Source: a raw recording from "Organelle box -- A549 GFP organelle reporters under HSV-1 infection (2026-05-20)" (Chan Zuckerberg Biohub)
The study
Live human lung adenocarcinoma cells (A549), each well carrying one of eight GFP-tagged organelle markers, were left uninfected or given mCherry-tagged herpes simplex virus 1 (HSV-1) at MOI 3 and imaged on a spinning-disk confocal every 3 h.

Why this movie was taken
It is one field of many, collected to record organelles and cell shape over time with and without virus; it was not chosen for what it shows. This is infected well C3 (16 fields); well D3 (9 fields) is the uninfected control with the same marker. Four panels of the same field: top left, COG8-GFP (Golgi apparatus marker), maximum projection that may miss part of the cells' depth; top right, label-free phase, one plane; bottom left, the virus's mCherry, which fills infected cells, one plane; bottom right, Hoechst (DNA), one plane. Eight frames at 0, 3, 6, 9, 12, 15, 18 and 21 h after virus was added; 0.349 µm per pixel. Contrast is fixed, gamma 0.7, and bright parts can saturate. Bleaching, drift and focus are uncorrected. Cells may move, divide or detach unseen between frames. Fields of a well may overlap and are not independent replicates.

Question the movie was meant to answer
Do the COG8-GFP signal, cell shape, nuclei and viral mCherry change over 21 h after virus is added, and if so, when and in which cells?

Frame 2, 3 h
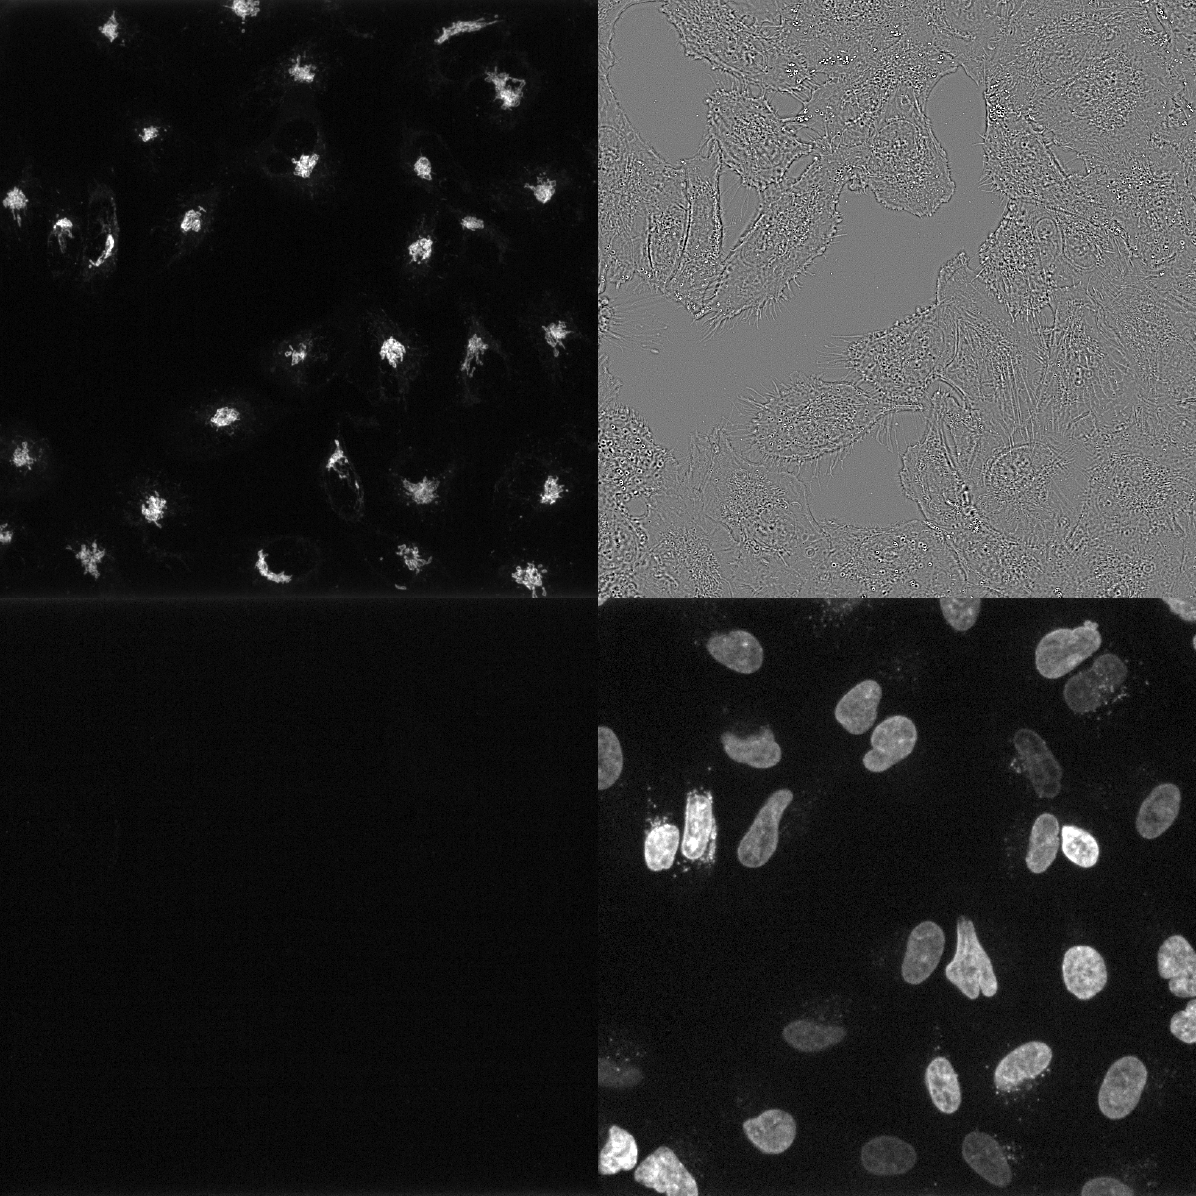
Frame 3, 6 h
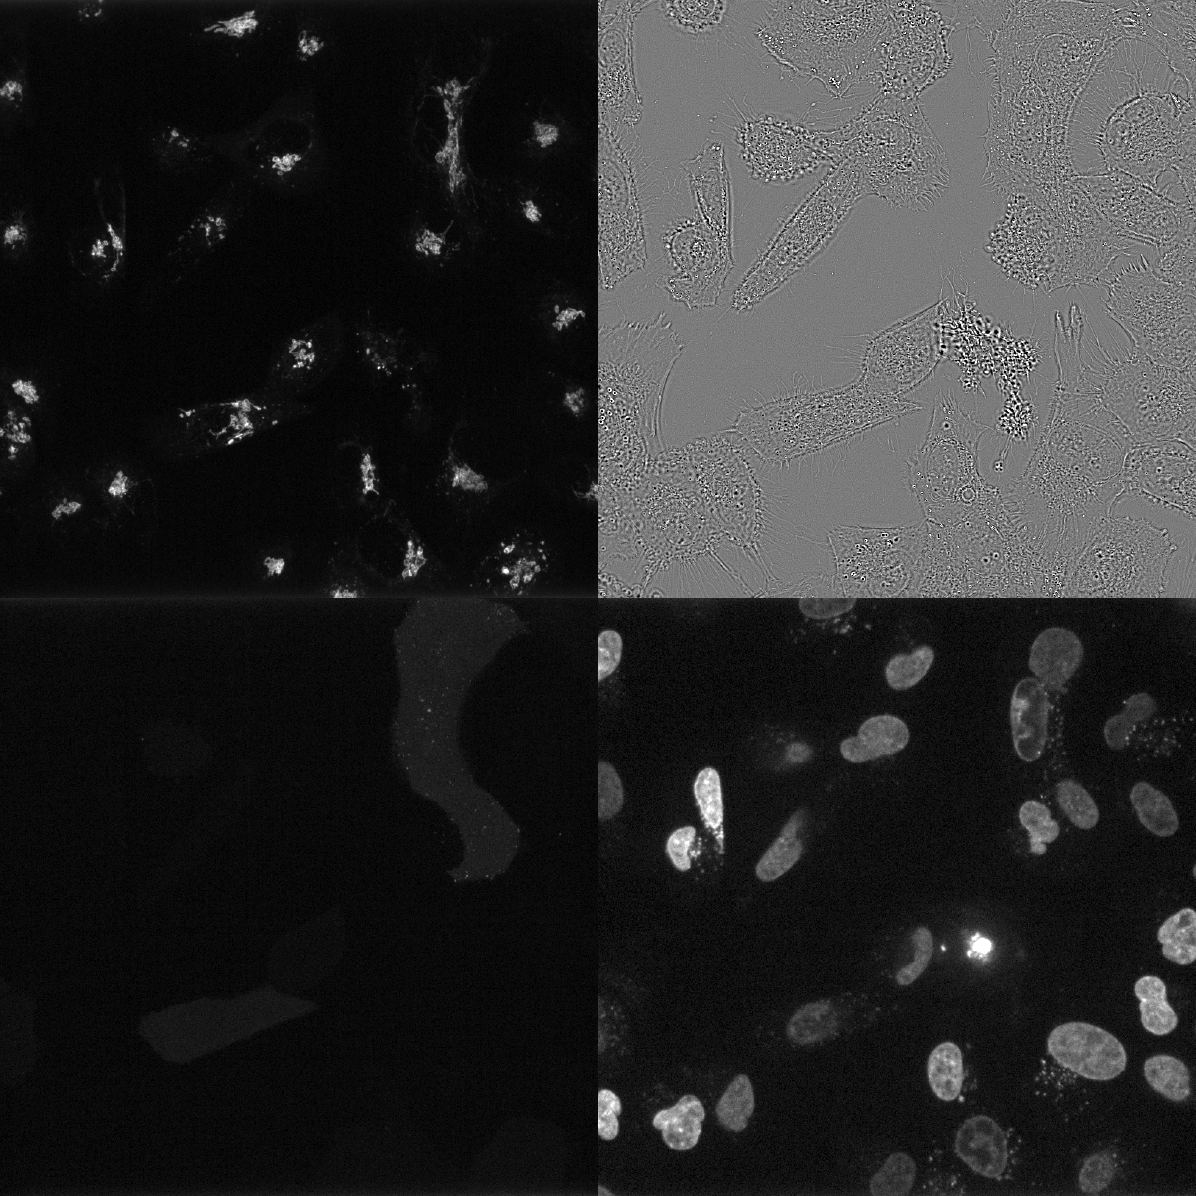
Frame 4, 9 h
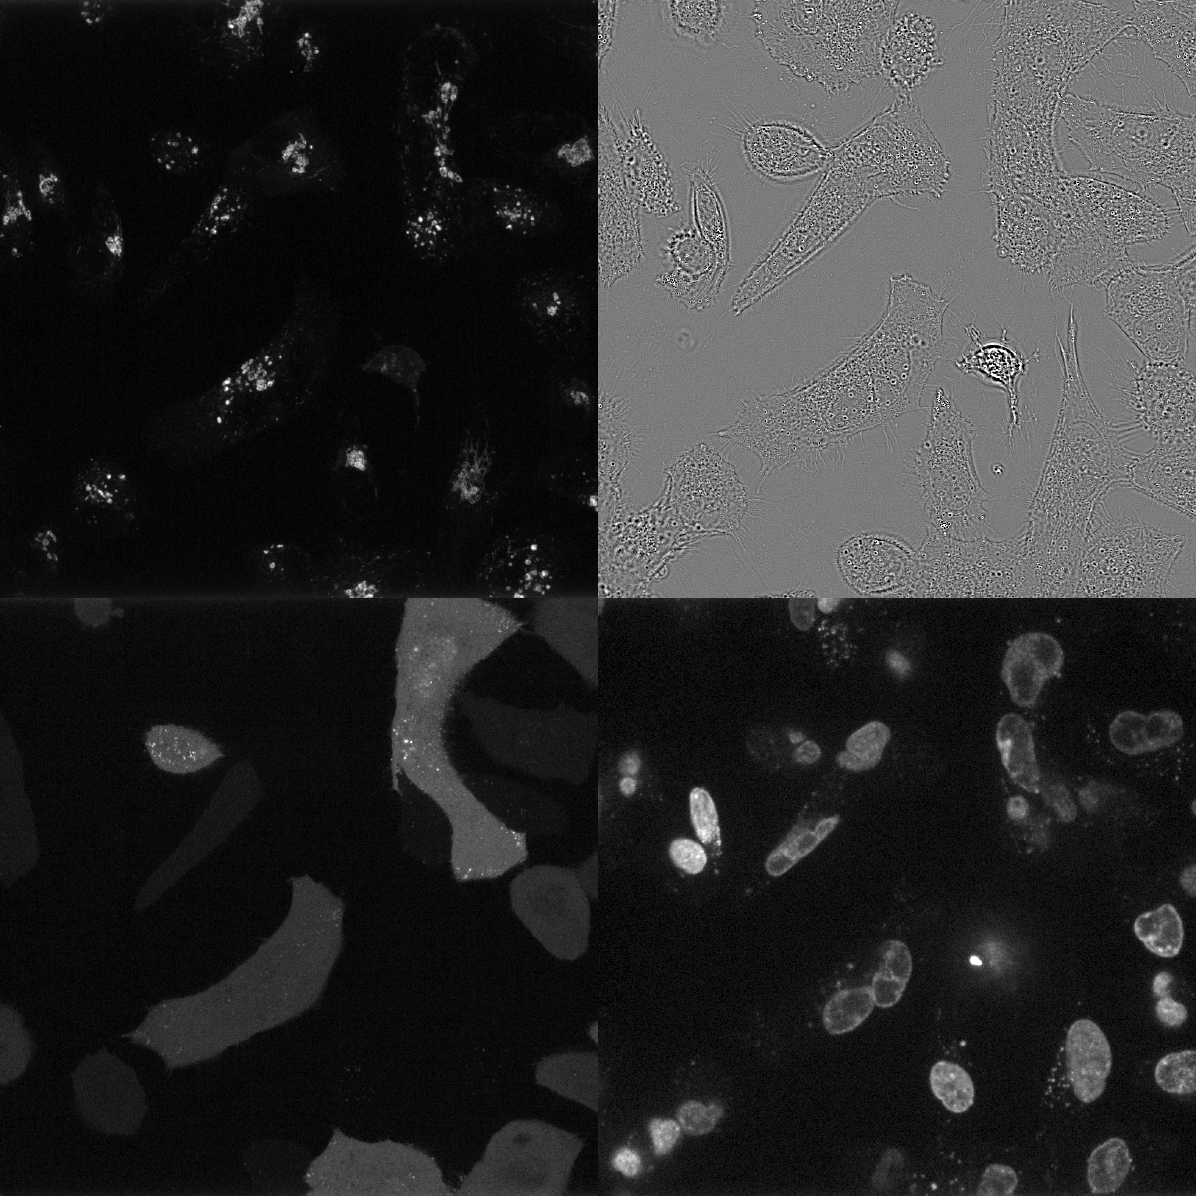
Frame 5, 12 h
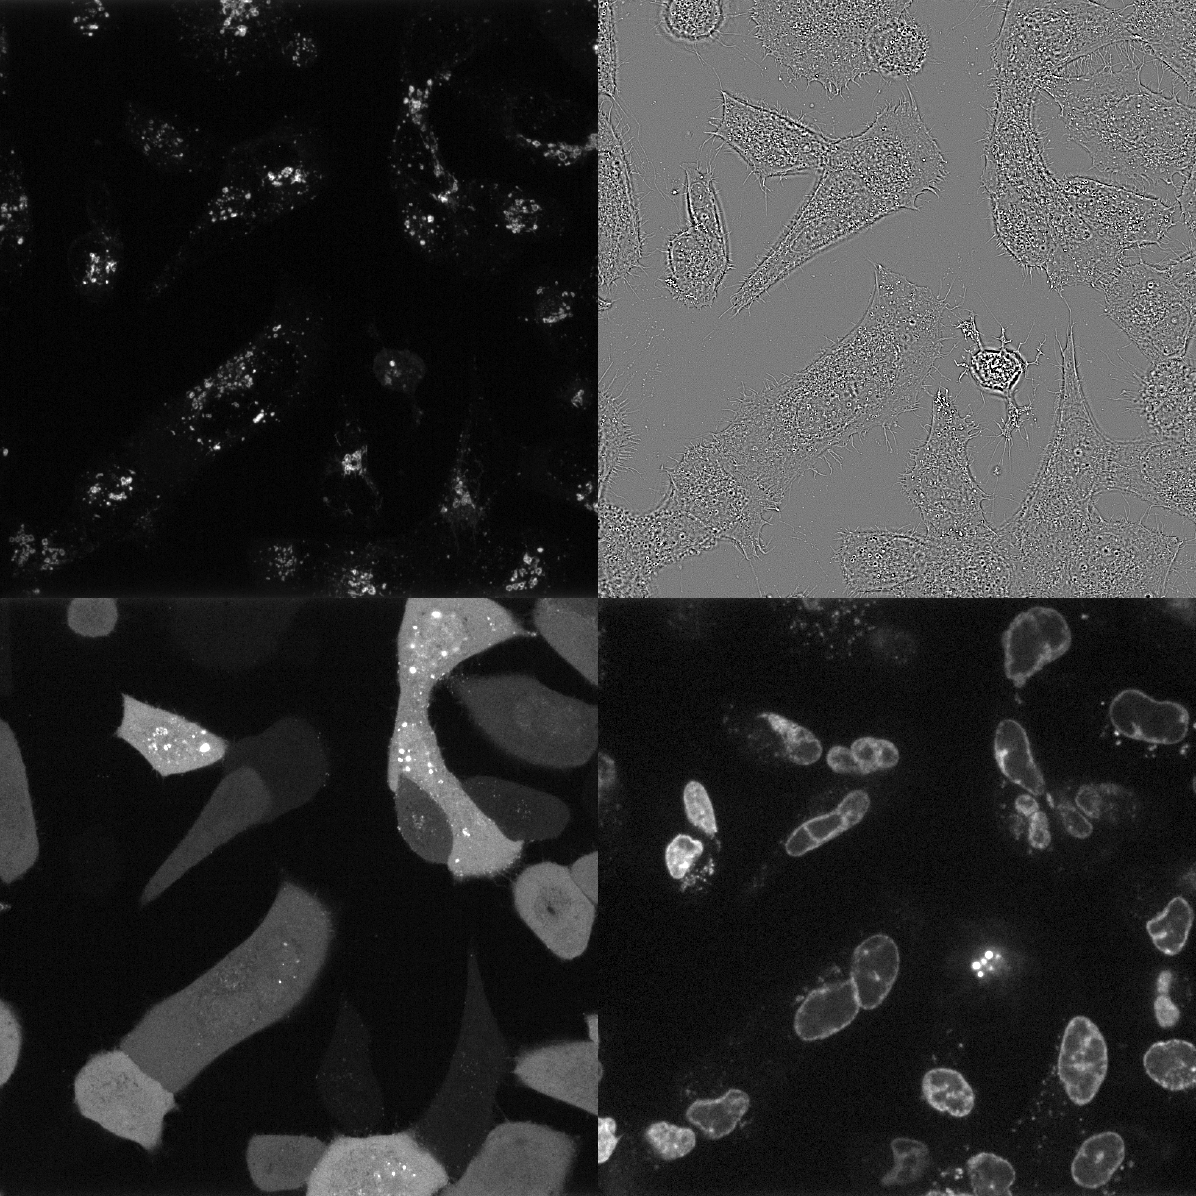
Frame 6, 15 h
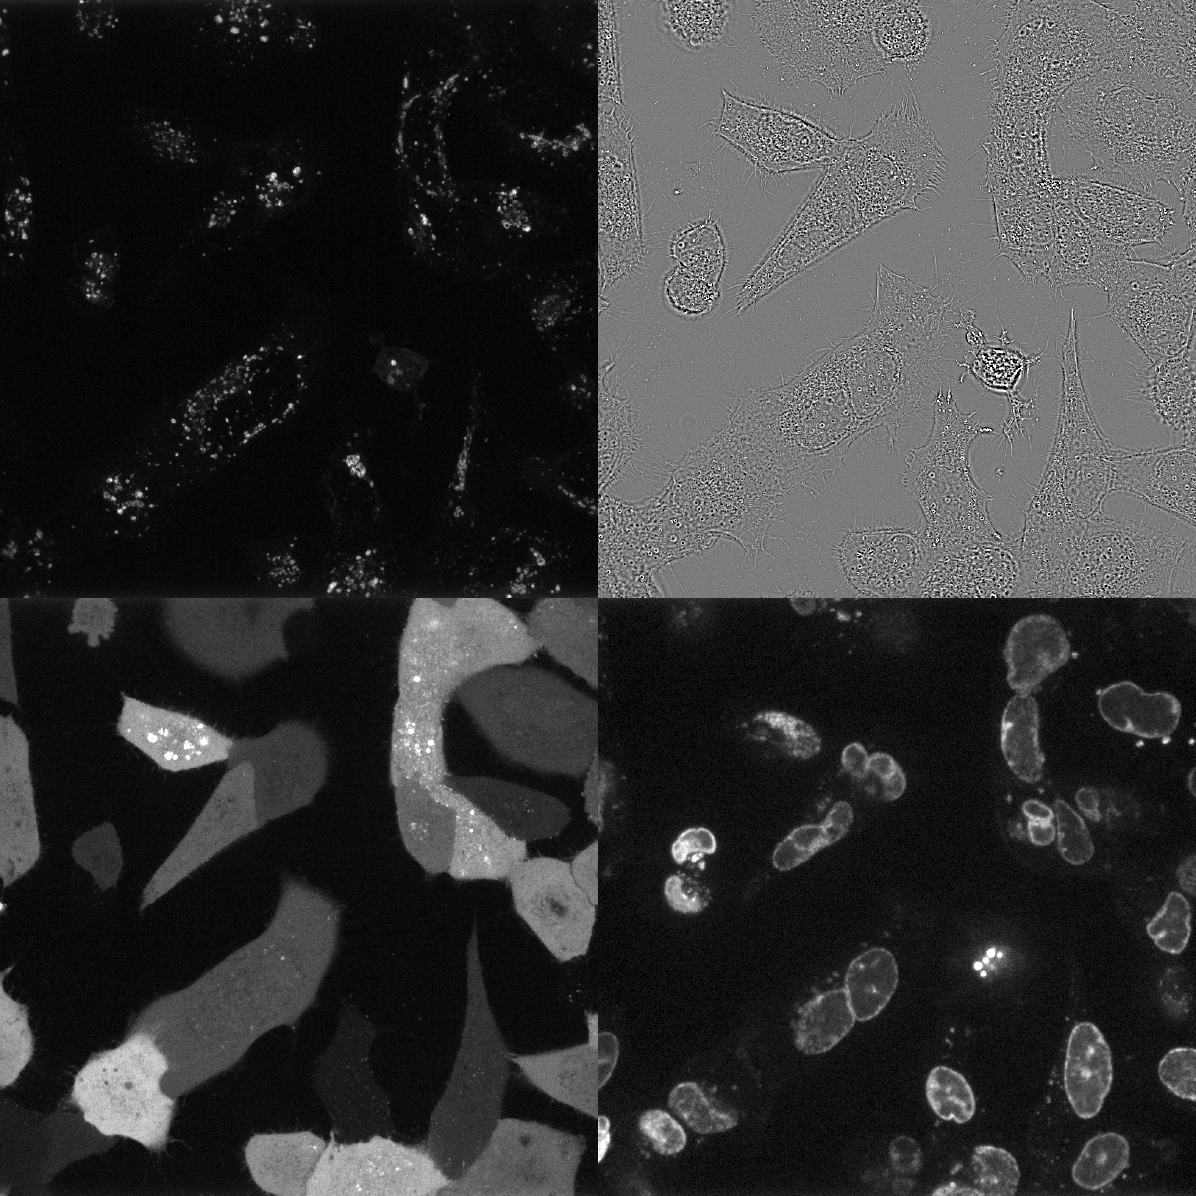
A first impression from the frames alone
Early local syncytium whose nuclei gather, one crossing about 40 µm. Three nuclei with separate Golgi clusters at 3 h lie in evenly bright mCherry with one elongated Golgi network at 6 h. Between 15 and 18 h the lower-limb nucleus leaves its limb, and all three press together in the upper part. The limb narrows to a strip while a dimmer neighbour occupies its side. The fusion itself was not seen. Nuclear clustering in syncytia is known to use microtubule motors. Here it would occur after Golgi dispersal, which suggests inward nuclear transport survives the loss of a compact Golgi, or that cytoplasmic contraction drags the nucleus. Fusion within 6 h is notably early, because de novo glycoprotein would have little time to accumulate; fusion directly by input virions is a possible alternative.

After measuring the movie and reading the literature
Nuclei of an early herpes-fused cell gather late
In one group of three herpes-infected lung cells that behaved as a single fused cell by 6 hours, the outlying nucleus left its arm of the cell between 15 and 18 hours and moved about 35 µm to join the other two; what moved it was not tested.

Fusion, its route and the force on the nucleus could not be tested: there is no bleaching, membrane dye, inhibitor or 3D nuclear stain. What can be seen is this. At the edge of the sheet three A549 cells appear to have become one by 6 h after HSV-1 was added. Three nuclei with three Golgi clusters at 3 h lie in one mCherry territory with one Golgi network at 6 h. mCherry varies by 8% along about 100 µm at 6 h, while touching neighbours are about ten times dimmer. A second pair in the field goes from five-fold different at 6 h to equal at 9 h, so the marker can reveal joining.

By 15 h the Golgi has broken from 2 objects into 44. Between 15 and 18 h the lower limb loses its nucleus and thins while staying mCherry-filled, and the widest nuclear spacing falls from 66 to 35 µm without field shift. The first reader's crossing needs correction. Hoechst content and a bright rim patch identify the wedged, mottled nucleus as the former middle one, so the limb nucleus moved 35 µm, the middle one 16.5 µm, and order was kept. This survives changing the outlines by 3 px. Against it, the matched contents still change by 18-22%, more than the 6-13% of reference nuclei.

Could the display have produced it? Fixed contrast, gamma and saturation cannot empty the limb, and few domain pixels saturate. The single Hoechst plane is the real weakness: a nucleus leaving focus while a hidden one entered could imitate the move (about 9%). The Golgi projection may overlay cells, which weakens the merged-Golgi evidence but not the mCherry evidence, which is one plane.

The count is small. Of 10 multinucleate domains in four infected fields of one well, 1 shows long late travel, 1 a move of about 11 µm, and 8 neither. Some pairs may have been binucleate at the start. Uninfected fields cannot score fusion.

Mechanism remains open. The second pair's domain contracts at the same interval, which favours contraction; the main domain's fixed foot and nearly unchanged in-field area oppose simple retraction. Microtubules were not imaged, and ICP0 is reported to dismantle them in Vero cells. Early fusion is not a puzzle: it lies between 3 and 6 h, when new viral mCherry appears; input-virion fusion is published for a special strain and receptor. Gathered nuclei in HSV-1 syncytia are described in fixed cells. What is left is one tracked live example.

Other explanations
1. Three separate cells with equal mCherry: about 4%. Against: neighbours about ten-fold dimmer while the domain varies 8%, and one Golgi network. 2. Multinucleate before infection: about 3%. Against: three separated nuclei and three Golgi at 0-3 h. 3. A hidden fourth nucleus rose into the plane and the limb nucleus left it: about 9%. One Hoechst plane cannot exclude it; the wedge footprint had no Hoechst at 12 or 15 h (-0.003, 0.004), and Hoechst content matches the known nuclei within about 22%. 4. Limb nucleus overtook the middle one: about 10%; Hoechst content and rim patch argue against. 5. Fusion by input virions: about 10%, untested. The virus's own mCherry is already made at 6 h, so new glycoprotein is not excluded. 6. Motor transport versus contraction, squeezing by the neighbour, or limb thinning as a result of the nucleus leaving: not separated.

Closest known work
Nearest: PMC10675736 (passages opened): HSV-1 strain HB94 fuses cells and 'the nuclei closely gathered on the same plane', forming syncytia at 24 h. Same: fusion and gathered nuclei. Differs: fixed Vero cells, low MOI, no tracking, no Golgi marker. Left as new: one live example in A549 in which a nucleus joins the group after the Golgi has scattered. PMC1779275 (passages opened): ANG path virions fuse CHO-nectin-2 cells within 3 h in cycloheximide, seen at 30-45 min, MOI 50 in its figure. Same: fusion before 6 h. Differs: a syncytial strain, a particular receptor, more virus; it shows input-virion fusion is possible, not that it happened here. PMC2882321 (passages opened): ICP0 dismantles microtubules in HSV-1-infected Vero cells; bears on the motor idea, no nuclear movement in the passages read. PMC10535440 (passages opened): UL24 mutants give syncytial plaques. PMC13556964 (passages opened): review of syncytium-forming HSV-1. Searches in checks returned no paper tracking nuclei in HSV-1 syncytia against Golgi dispersal; they cover titles and abstracts of open papers only. The first reader's statement that clustering is known to use microtubule motors was not confirmed in any paper opened.

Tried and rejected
Watershed of touching nuclei failed; hand outlines replaced it and were tested by shrinking and growing 3 px with reference nuclei as controls. The background box of a check is contaminated from 12 h; grey 10 used instead. Thresholding merged nuclei in C3_8, so only its hand-outlined limb nucleus is quoted. An earlier reading that gathering repeats across fields was too broad: the count of a check reduces late long travel to 1 of 10 domains. Field shifts up to 23 px before 6 h mix with cell movement, so no early speed is claimed. One search was refused.

